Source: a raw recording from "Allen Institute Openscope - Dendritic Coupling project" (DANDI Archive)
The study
Awake, head-fixed mice, free to run on a wheel, watch Gabor-patch sequences or natural movies to which they were habituated and whose patterns are violated in later sessions. Two depths of visual cortex are imaged at once to ask whether coupling between apical dendrites and cell bodies depends on how well visual input matches predictions.

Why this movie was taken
It is one recording of many, not chosen for what it shows, and may be uneventful. Male mouse 660986 (Rbp4-Cre;Camk2a-tTA;Ai93, 91 days old), anteromedial visual area; two-photon GCaMP6f in layer 5 pyramidal neurons, brighter when calcium rises with activity. Left: nominal depth 17 µm, aimed at apical dendrites. Right: 354 µm, aimed at cell bodies. A bright cell can ghost at the same spot in the other panel. Gabor sequences ('rotate' block: four 0.3 s images, then 0.3 s blank, every 1.5 s) run throughout; pattern-violating sequences at 7.9-10.6 s and 33.4-36.1 s. Recorded running speed is 0-1 cm/s. The clip lasts 42.55 s, 160 frames about 0.27 s apart, each averaging 3 raw frames (11.2 Hz). Motion-corrected and denoised by the authors; panels shrunk, contrast fixed separately, gamma 0.7. Scale not recorded; orientation may be rotated or mirrored.

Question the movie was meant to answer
How does calcium activity in each plane behave during regular and pattern-violating sequences, and is it related between the planes?

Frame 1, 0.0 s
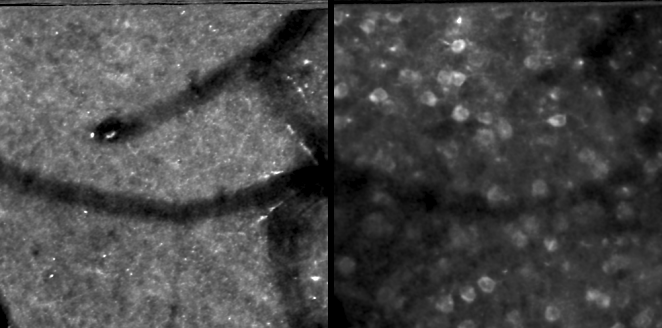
Layer 5 pyramidal neurons of the anteromedial visual area are being sampled at their two ends: apical tufts just under the pia, and cell bodies more than 300 µm below. In such neurons, feedforward input arrives largely on basal dendrites, whereas layer 1 tufts receive much long-range feedback. Other work shows that back-propagating spikes and dendritic calcium spikes can link the two compartments. The experiment asks whether that link changes when a learned Gabor sequence is violated; here the familiar sequence is running and the mouse is nearly still.

In the superficial plane, tuft branches too fine to separate form a dense, grainy neuropil with scattered bright puncta, probably dendrite cross-sections or short segments. Unlabelled surface vessels cut through it, and the lower one casts a matching shadow on the deep plane by blocking light. Deeper, somata appear as rings because GCaMP6f fills the cytoplasm and is largely excluded from the nucleus, as in healthy expressing cells.

Some somata are much brighter than their neighbours, but one frame cannot separate recent spiking from higher expression or better focus. No population-wide calcium surge is evident, and no branch can be traced to its soma, so coupling must be judged from timing.

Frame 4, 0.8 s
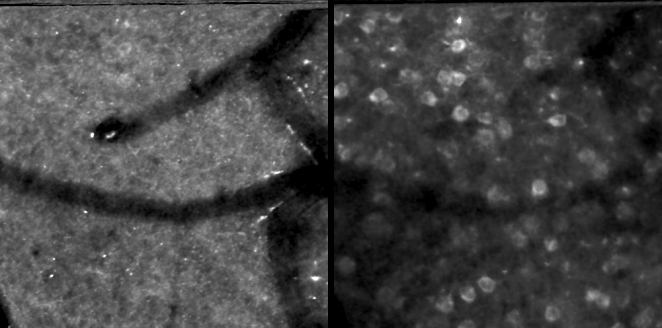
One layer 5 neuron has probably just fired a burst of spikes, opening voltage-gated calcium channels and loading its soma with calcium. Its cell body, at the edge of the vessel shadow in the deep plane, is dim through 0.3 s, clearly brighter by 0.5 s and still bright now. That fast rise and slower fade fit GCaMP6f, whose signal outlasts the spikes. Two other somata, at the edge of the deep plane nearest the tuft panel, also load, one weakly at 0.5 s and one more strongly by 0.8 s. Most neighbours do not, so this is firing by a few cells.

Counting back in 1.5 s steps from the later sequences puts a sequence onset near 0.4 s, so the first Gabor image could have driven the first cell, but a single coincidence cannot exclude spontaneous firing.

The diffuse signal moves the other way: from its raised level at 0.0 s, neuropil declines together in the tuft plane and between the deep somata, perhaps as an earlier population event clears. No tuft branch brightens. The firing cell's own tuft may lie outside the field, stay below detection in dense neuropil, or not have been invaded by the spikes.

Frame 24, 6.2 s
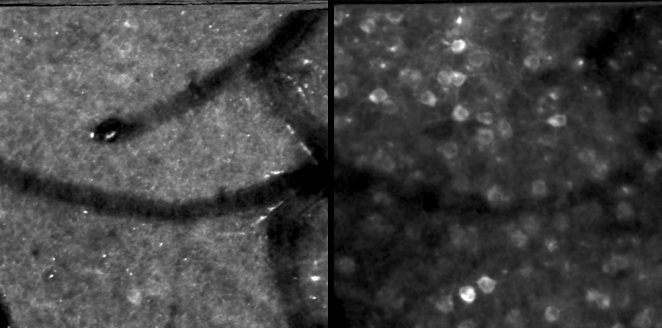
Layer 5 is firing sparsely, with neurons taking turns, and the tufts now show their first clear events. The soma beside the vessel shadow has cleared most of its calcium by 1.6 s and stays dim through the onset near 4.9 s, which weakens the idea that the first Gabor image reliably drives it. A soma far from it loads strongly by 2.7 s and is fading at 3.5 s. Two neighbouring somata then load together by 5.1–5.4 s, with a third near the tuft-panel side. By 6.2 s one of the pair has lost about two-thirds of its rise while the other stays bright, probably because it fired more or later spikes.

The soma-shaped spots in the tuft plane at 2.7 and 5.4 s sit exactly at these cells' positions and follow their time course. They are almost certainly ghosts, at roughly a quarter to a third of the deep signal.

Real tuft calcium appears elsewhere. A few short branches between the vessels flash at 1.6 s. At 5.1–5.4 s thin, branching processes load below the lower vessel and beside the vessel junction at the field edge, with no deep structure of that shape beneath them. They fade by 5.6–5.9 s, sooner than the somata. Loading in the same interval as the bursting pair makes this a candidate for somato-dendritic coupling, but no branch can be followed to a soma.

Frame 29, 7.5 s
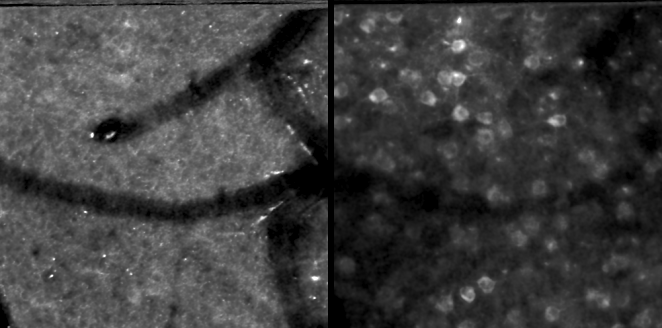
The two neighbouring layer 5 somata are clearing calcium, with no visible sign of renewed firing. The brighter one fades steadily from 6.2 s, and its cytoplasmic ring around a dark nucleus reappears by 7.5 s. Its neighbour, already lower at 6.2 s, also keeps falling. Calcium pumps and exchangers are probably removing the ion while GCaMP6f releases it, which spreads the recovery over about a second.

By the timing inferred earlier, a regular sequence starts near 6.4 s, so nearly all four of its images fall here. No other soma shows a clear transient, only one small punctum at 7.2 s, which suggests that this familiar sequence evokes sparse or weak spiking among these cells, although single spikes could go undetected.

The soma-shaped spot in the tuft plane fades alongside the bright cell, further supporting a ghost. No tuft branch loads, and the diffuse neuropil signal sinks in both planes to about the lowest level seen so far. The violation will therefore arrive on a quiet, falling baseline, from which even a modest population rise should stand out.

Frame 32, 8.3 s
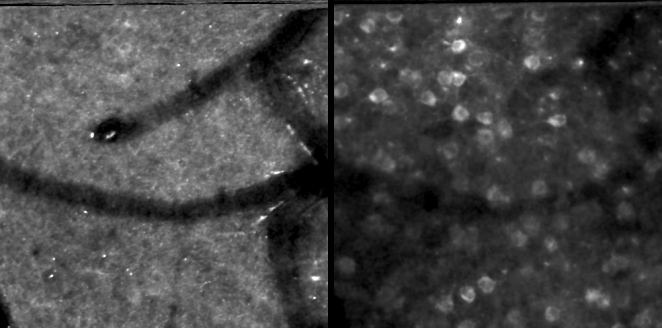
As the first pattern-violating sequence begins, a few layer 5 neurons fire and calcium rises modestly across the neuropil of both planes. The clearest cell is a soma beside the dark vessel region, on the side of the deep plane farther from the tuft panel. It stays dim through 8.0 s, then brightens around its cytoplasmic ring by 8.3 s, so calcium entered within that single interval. Central somata and some near the deep plane's lower edge brighten more weakly.

The sequence started at 7.9 s, so the first or second image could have driven the cell. That does not make it a surprise response. In an earlier experiment with closely similar sequences, only the fourth image was replaced (PMC10860604); if the same holds here, these cells fired before the pattern was broken, and an ordinary image response or spontaneous firing would look the same. Repetition in the next violating block would help.

In the tuft plane the diffuse signal climbs about 5% from its low at 7.8 s, and the deep neuropil rises with it. Many tuft processes may be gaining a little calcium, perhaps with a change in arousal, but a shared optical change is not excluded. Short segments also begin to brighten at the field corner below the lower vessel, so the tufts are not silent.

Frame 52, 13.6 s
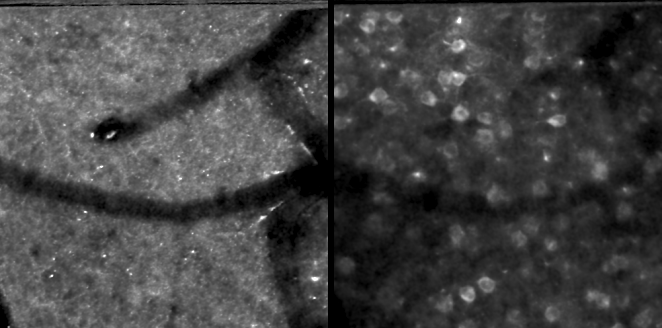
Layer 5 neurons keep firing in turn through the violating sequences and beyond, while small groups of tuft branches flash. The soma that loaded at 8.3 s peaks at 8.6 s and clears quickly; another above the vessel shadow peaks at 9.1 s and is dim by 10.2 s. By 11.0 s two neighbouring somata near the deep plane's lower edge brighten together. They loaded after 10.2 s, so the fourth violating image, the blank or the returning regular sequence could be responsible. Their matching spots in the tuft plane are ghosts.

During the violating block the tuft events are brief and local: a fan of branches at the field corner below the lower vessel peaks at 8.6 s, and beaded segments below that vessel peak at 9.6 s. Neither has a matching deep shape.

A much wider event follows, peaking at 13.4 s and already fading at 13.6 s. Many branch segments and puncta on both sides of the upper vessel's tip load together as diffuse neuropil rises. Two compact, ringless deep spots, perhaps apical trunks of deeper cells, flare in the same frame. Their matching timing is compatible with somato-dendritic coupling, but no branch links them. This comes nearly three seconds after the violation ended, so surprise is an unlikely direct cause.

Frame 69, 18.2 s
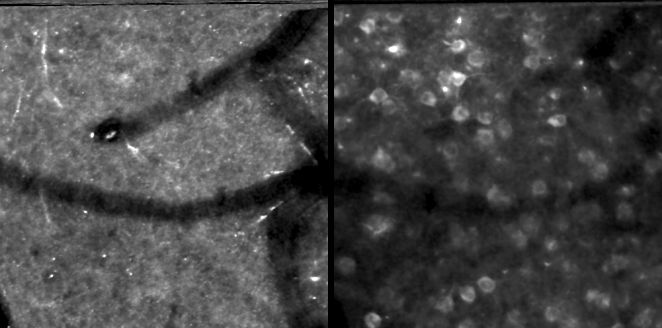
By 18.2 s calcium has risen along whole stretches of apical tuft, the clearest dendritic event so far. Branches begin to show at 17.9 s and peak here; some run tens of times their own width, and a short bright segment with fine processes appears beside the tip of the upper vessel. They load during a regular sequence. Their thin, branching form, with no such shape beneath, rules out soma ghosts for most of them. Back-propagating spikes or dendritic calcium spikes could both produce this; the sampling cannot separate them.

The somata meanwhile take turns: one beside the vessel shadow at 14.5 s, one near the tuft-panel side at 15.3 s, its touching neighbour at 16.1–16.6 s, then a central cell at 17.4 s.

Tuft calcium accompanies some of these. A single branch segment is lit at 14.2–14.5 s. Several segments load at 16.1–16.3 s, while the touching neighbour fills to near saturation, another candidate coupling event that is distinct from that cell's round ghost. At 18.2 s two compact, ringless deep spots peak in the same frame as the long branches, after two somata that peaked at 17.9 s. The spots may be trunks of deeper neurons, which would place the coupled cell bodies outside the imaged plane, but ownership is unproven.

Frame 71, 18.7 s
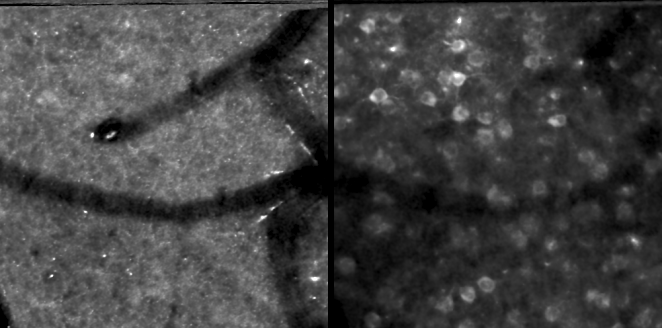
The apical tuft event is ending: the branches that loaded together by 18.2 s lose about half of their calcium signal by 18.5 s and have nearly merged back into the neuropil by 18.7 s. Their parallel decline suggests one brief dendritic event rather than sustained input. Such thin processes have a large membrane area for their volume, so pumps and exchangers probably clear them quickly; in other layer 5 neurons of visual cortex, calcium events are also faster in dendrites than in somata (PMC6974354). Bright segments beside the vessels keep their shape, arguing against a focus shift and marking them as static signal. The diffuse neuropil, raised since about 17 s, falls in both planes.

Two compact, ringless deep spots fade over the same interval, which keeps alive the idea that they are trunks of the same neurons, although several somata fade too. Meanwhile a soma near the tuft-panel side, near its resting level at 18.5 s, begins to brighten by 18.7 s, with a faint rounded ghost at its position in the tuft plane.

A regular sequence begins near 18.4 s without reloading these branches; on the far side, a compact deep spot flares.

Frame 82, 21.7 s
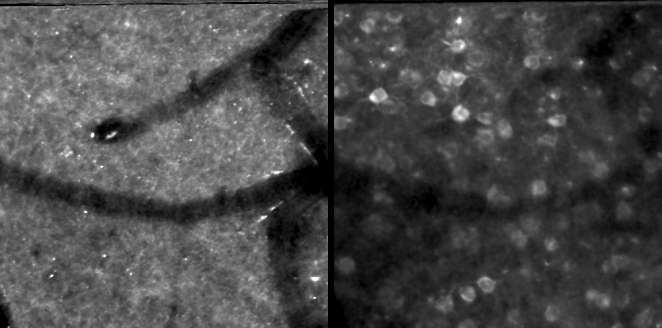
A layer 5 neuron near the tuft-panel side probably fires a strong burst. Its soma, just starting to load at 18.7 s, fills to saturation by 19.0 s, and thin processes on both flanks show calcium reaching its proximal, probably basal, dendrites. Part of the signal falls by 19.8 s, but the soma rises slightly again at 20.3 s and stays raised through 21.7 s, which suggests further spiking. By the inferred timing the burst falls in the middle of a regular sequence, so surprise is not required.

The patch at its position in the tuft plane flares and fades with it, as a ghost should. A thin, beaded branch beside that patch also lights up at 19.0 s and fades within half a second. Its course does not follow the soma's own processes below, so it is probably real tuft calcium. It peaks in the same interval as the burst, making this one of the better candidates for coupling, though the branch cannot be traced down.

By 21.4–21.7 s, around another regular onset, diffuse neuropil rises in both planes and a cluster of puncta beyond the upper vessel's tip brightens. The cluster has no matching soma, so it is probably dendritic calcium within a broader population rise. A central soma and a few others load at the same time.

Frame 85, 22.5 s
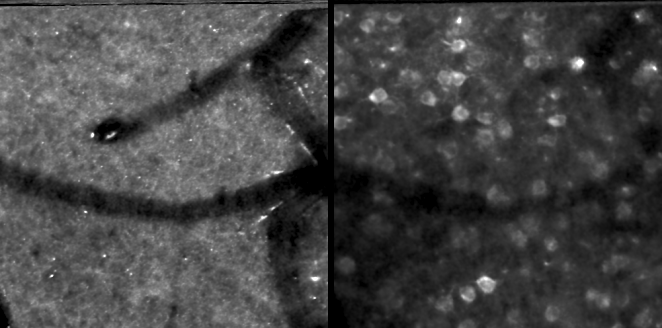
Sparse layer 5 activity continues, now with a cluster of calcium rises late in a regular sequence. A compact, ringless structure beside the upper vessel's shadow holds a modest signal through 22.2 s, then fills to near saturation by 22.5 s. Over the same interval a soma near the deep plane's lower edge brightens sharply, and a bright-tipped cell at the far edge is also loaded. By the inferred timing this falls around the third-to-fourth image, so shared visual drive is possible, but so is chance. Another soma in the middle of the far half peaks at 21.9 s and is fading by 22.2 s, as is one at the edge nearest the tuft panel, so these cells do not fire as one group.

The compact structure could be a thick apical trunk or the cap of a soma. The spot at its own position in the tuft plane is a ghost. Faint, thin streaks also appear in the tuft plane above the upper vessel from 21.9 s. They precede the compact structure's flare and are too weak to assign to a neuron. The cluster beyond the upper vessel's tip has faded and the diffuse neuropil is falling, consistent with a brief event that is now clearing. Coupling gains little support here.

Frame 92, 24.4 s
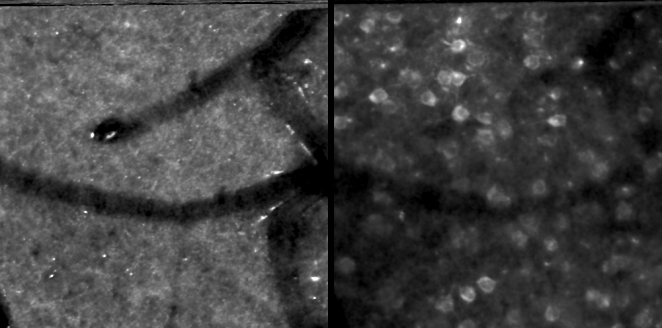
A layer 5 neuron at the deep plane's edge nearest the tuft panel probably fires a burst. Its soma loads to near saturation between 22.7 and 23.0 s, then clears to a modest level by 23.8–24.1 s. By the inferred timing this straddles the blank and the next regular onset, too close to say which stimulus, if any, drove it.

At 23.0 s a short, oblique process also brightens in the tuft plane, near but offset from this soma's ghost, and it is gone by 23.5 s. Its thin shape and offset make it a candidate for real dendritic calcium that coincides with somatic firing. One coincidence with no traceable link cannot show that both belong to one cell.

The cells active at 22.5 s meanwhile recover. The compact structure shrinks to a small bright core by 23.0 s, and the lower soma's ring re-emerges without new loading. By 24.1 s a small, irregular process lights up below the vessel shadow, perhaps a dendritic segment, and a few tuft puncta near the field edge below the lower vessel brighten at the same time. They lie away from it and there is no visible connection, so this is a weak coincidence.

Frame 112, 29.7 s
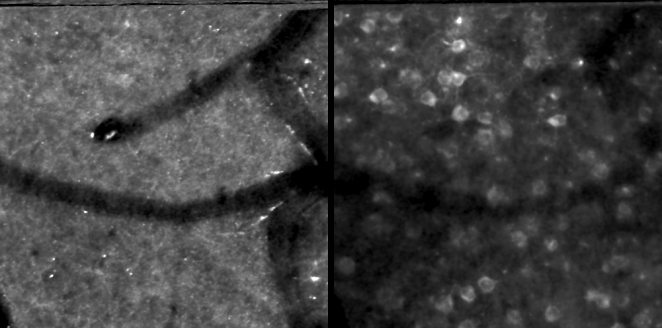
Layer 5 somata are mostly quiet through this stretch of regular sequences, but one fine process in the tufts stays lit unusually long. About six small puncta, strung roughly in a line across both vessels, load from 26.2 s, plateau at 26.5–27.0 s and fade by about 27.6 s. Their beaded, aligned form suggests one thin process with swellings or spines, perhaps a dendrite and perhaps an axon, and their second-long plateau suggests repeated activity rather than one spike. No soma loads with them, although a diffuse deep process brightens weakly at 26.2–26.8 s.

The soma that loaded at the first violating onset gives a small transient at 24.9 s, again shortly after a sequence onset, here a regular one.

The compact structure beside the upper vessel's shadow is a small core until 27.6 s, fills by 27.8 s and is back to its core by 28.9 s, so this dendritic trunk or soma cap probably carried another brief burst. At 22.5 s it loaded late in a sequence; this time it loads during the first or second image. The differing phase weakens the idea that one particular image drives it. Only a spot at its own position flares clearly with it in the tuft plane, again a ghost.

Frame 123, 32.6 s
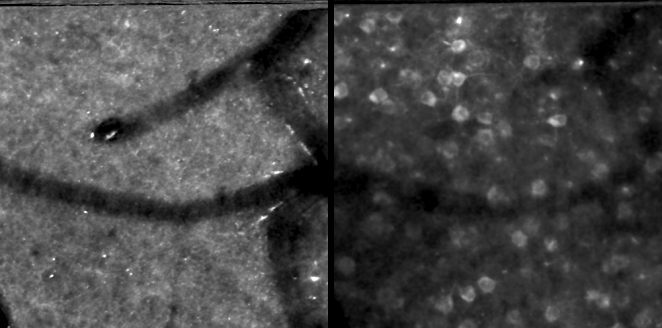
The compact structure beside the upper vessel's shadow fires again, probably in a burst. It starts to fill at 30.2 s, is saturated by 30.5 s, and takes nearly two seconds to shrink back to its core. This loading straddles a sequence onset near 30.4 s, whereas earlier ones came late in a sequence or during its first images. It does not reload after the onset near 31.9 s. Firing without a fixed stimulus phase therefore fits best.

A soma below the lower vessel's shadow brightens by 30.2 s, recovers partly, and loads again by 31.8 s; a central soma peaks with the compact structure at 30.5 s. By 32.6 s, midway through a familiar sequence, calcium has risen in a soma at the edge nearest the tuft panel and in one within the vessel shadow. No violation is needed for such clustering.

The tuft plane is not silent. Besides the compact structure's ghost, a thin branch near the field edge flashes at 31.8 s, and diffuse neuropil rises in both planes at 31.6 s and again at 32.6 s. These rises during regular sequences show that the population signal was already fluctuating shortly before the next violation.

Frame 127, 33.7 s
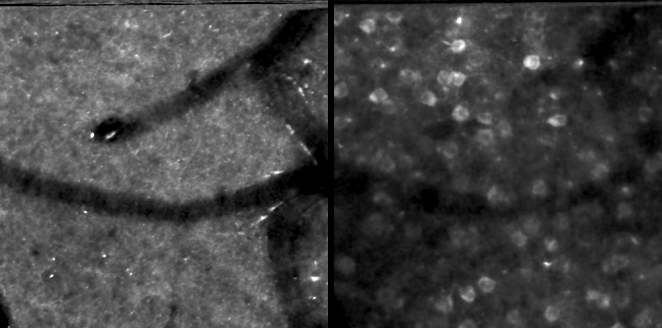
One layer 5 neuron probably fires a burst just as the second violating block begins at 33.4 s. Its soma, lying between the central cluster and the compact structure, keeps a faint ring through 33.5 s and then fills with calcium by 33.7 s. It is the same cell, by position, that loaded at 8.3 s, 0.4 s after the first block's onset. Between the blocks its only other transient was a small one at 24.9 s, shortly after a regular onset, so it has ignored most regular sequences yet fired at both violating onsets.

That repeat is striking but not proof of surprise coding. It is one cell among dozens and only two trials, and if the fourth image is the altered one, as in an earlier experiment of this design (PMC10860604), the cell fired before the pattern broke. In that design patch orientation varies between sequences, so it may prefer particular sequences.

A compact structure below the lower vessel's shadow also brightens by 33.7 s, probably a dendritic segment. Activity was already changing before the violation: a small far-side spot peaks at 33.2 s and fades by 33.5 s.

In the tuft plane a few short segments above the upper vessel load from 33.5 s and peak at 33.7 s, apart from the burst cell's ghost. They start just before the soma fills, so this is a candidate for coupling only. Diffuse neuropil falls.

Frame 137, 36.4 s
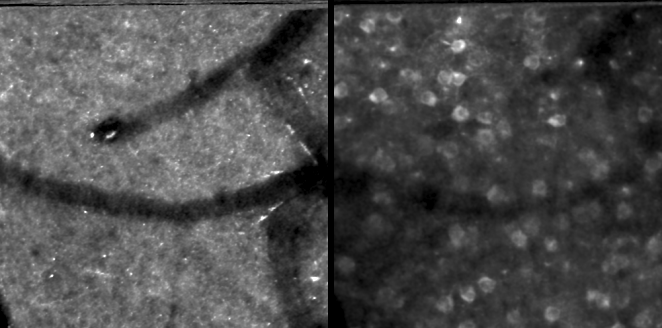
As the violating block ends, calcium rises broadly across the neuropil, the strongest diffuse event so far. The tuft plane climbs gradually through the second violating sequence, then jumps between 36.1 and 36.4 s to about 9% above its quiet level, and the deep neuropil rises with it. Static bright segments beside the vessels gain no more than the neuropil around them, which fits added neuropil light better than a simple brightness change, though an optical contribution remains possible. Synchronous tuft and axon activity, perhaps from arousal or feedback, is the likely source.

The rise comes just after the fourth violating image, during the blank and the next regular onset, so a response to violation is possible. However, the end of the first block brought only a small rise, and regular sequences brought comparable, smaller ones at 13.4, 17.7 and 21.7 s.

The somata do not surge as one. The cell that loaded at 33.7 s is close to baseline by 35.6 s and does not visibly reload after the second violating onset near 34.9 s. An irregular far-side structure loads at 34.3 s, and a soma below the vessel shadow peaks at 35.9 s. At 36.4 s another soma below the shadow begins to load together with short branches below the lower vessel and at the tuft field's edge. These are candidates for coupling, without a visible link.

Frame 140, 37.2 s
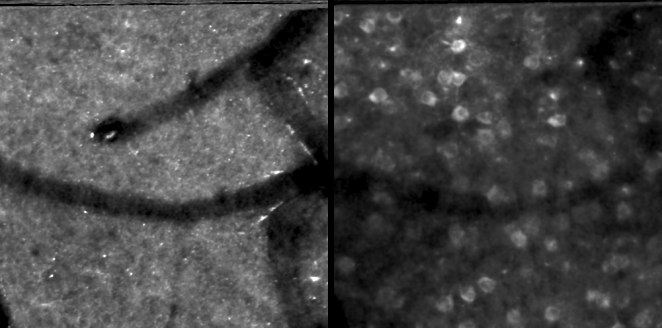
Both compartments are recovering from the broad event as the familiar sequence resumes. The diffuse neuropil is still near its peak at 36.7 s and falls together in the two planes by 37.2 s, though not yet to baseline. The thin branches below the lower vessel and at the field's edge are much dimmer by 36.7 s and gone by 36.9 s, so their calcium rise was brief, like the 18.2 s event though weaker and more local. Bright segments along the vessels keep their shape, which argues against a focus shift and fits clearance by pumps and exchangers.

The layer 5 somata below the vessel shadow do not recover in step. The later neighbour, the candidate partner of those branches, peaks at 36.7 s and has lost most of its signal by 37.2 s. The one that loaded first stays raised and even brightens a little, which suggests further spiking. Thin dendrites can clear calcium faster than somata, so the branches ending before their candidate partner neither confirms nor excludes coupling.

By the inferred timing, the regular sequence is now at about its third image, and no new broad rise accompanies its return.

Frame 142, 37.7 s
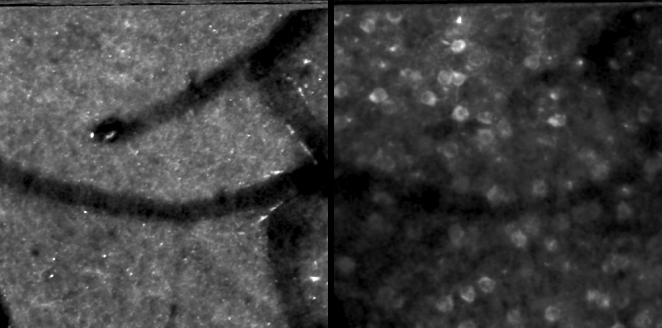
Calcium is clearing quickly across both compartments as the familiar sequence reaches its fourth image and the closing blank. The diffuse neuropil drops sharply between 37.5 and 37.7 s in the tuft and deep planes together, ending the broad rise that followed the violating block. Vessel territory darkens too, so a shared optical or blood-volume change may add to the fall.

Most somata hold steady or fade. The soma below the vessel shadow that loaded first is still raised at 37.5 s and starts to dim by 37.7 s; a cell touching it and a small deep spot nearer the vessel brighten briefly at 37.5 s. Its later neighbour, the candidate partner of the earlier tuft branches, is nearly back to baseline. Any other spiking here is probably too sparse for GCaMP6f to reveal.

The branches seen below the lower vessel at 36.4 s do not reload. A different short segment nearer the field's edge lights up at 37.2–37.5 s and is fading by 37.7 s, so tuft activity continues locally. About one full regular sequence after the violating block, neither compartment shows a sustained response.

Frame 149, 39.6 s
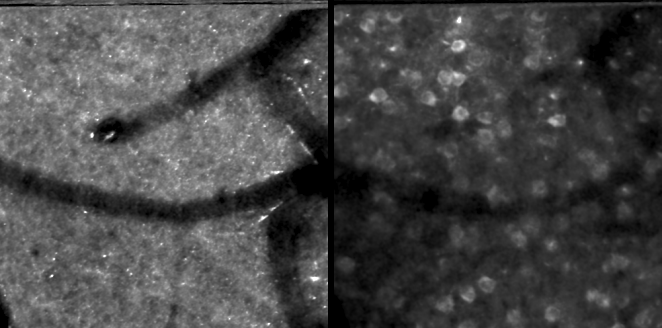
Calcium is probably rising across the superficial neuropil again, while layer 5 somata stay mostly quiet. The tuft plane bottoms out near 38.0 s, then brightens diffusely to a peak at 39.6 s, most visibly between the two vessels and with many small puncta. No individual branch stands out as at 18.2 s, so many fine processes may each be gaining a little calcium, perhaps in tufts and in layer 5 axons, which also reach layer 1. Vessel interiors change much less than neuropil, but a slight shift in focus or overall brightness could still contribute.

The soma below the vessel shadow that stayed raised after the violating block keeps fading through 38.5 s without reloading, as expected of calcium clearance. No somata surge, yet the diffuse signal between them rises in parallel with the tufts. Dendrites and axons of many cells may be co-active across depth, though light shared between planes could also link the two signals.

By the inferred timing a regular sequence starts near 39.4 s, but the rise begins before it, so visual drive is uncertain. Having no violation nearby, it shows that such diffuse events need none.

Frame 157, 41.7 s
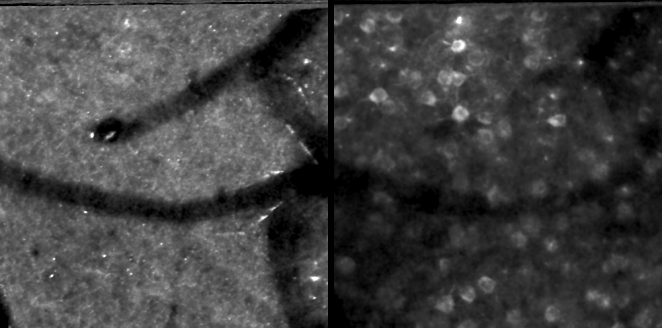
The superficial neuropil fluctuates before returning to rest, probably as many fine tuft processes, and perhaps axons, load and clear calcium. Its diffuse signal drops at 39.9 s, rises again at 40.4–40.7 s late in a regular sequence, and only then falls to a clearly lower level by 41.7 s. At 40.7–40.9 s short tuft segments brighten along the lower vessel's upper border, so part of this second rise is local dendritic or axonal signal. The deep background follows the same course, so a shared optical or blood-volume effect remains possible. After the regular onset near 40.9 s the tufts hold or decline, so the familiar first image is not a reliable driver.

Layer 5 somata stay sparsely active. The soma that loaded at 2.7 s brightens by 40.4–40.7 s and again by 41.7 s, while a cell near the tuft-panel side, active earlier at 16.3 s, brightens briefly at 40.7 s. By 41.5 s a small soma or process appears above the lower-edge group. The second tuft rise and the 40.7 s cell coincide, but no branch links them, and rounded tuft-plane patches are probably ghosts, so coupling gains little support.

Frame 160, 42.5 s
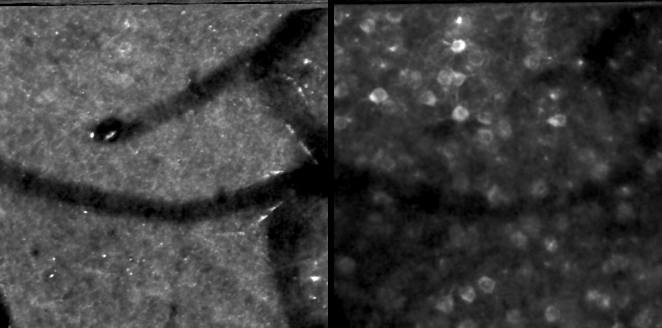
Both compartments are nearly at rest as the recording ends, through the last images of a familiar sequence, the blank and the next onset inferred near 42.4 s. The superficial neuropil stays at its lowered level and no long tuft branch loads, so the earlier diffuse rises were transient. Among layer 5 somata, the cell that loaded at 2.7 s keeps a raised signal, and one near the tuft-panel side brightens slightly, too little to call a burst. The small soma or process above the lower-edge group fades, as expected of calcium clearance.

Across the clip, somata fire sparsely and in turn, tuft branches load in brief events, and a diffuse neuropil signal rises and falls together in both planes. The largest branch events came during regular sequences. The largest diffuse rise came as the second violating block ended, but the first block ended without one. One soma fired at both violating onsets. Coincidences of branches with somata or compact deep spots, near 5.1–5.4, 13.4, 16.1, 18.2, 19.0, 23.0 and 36.4 s, are compatible with coupling. With no traceable tuft-to-soma link and only two violating blocks, this clip cannot show whether violation changes it.

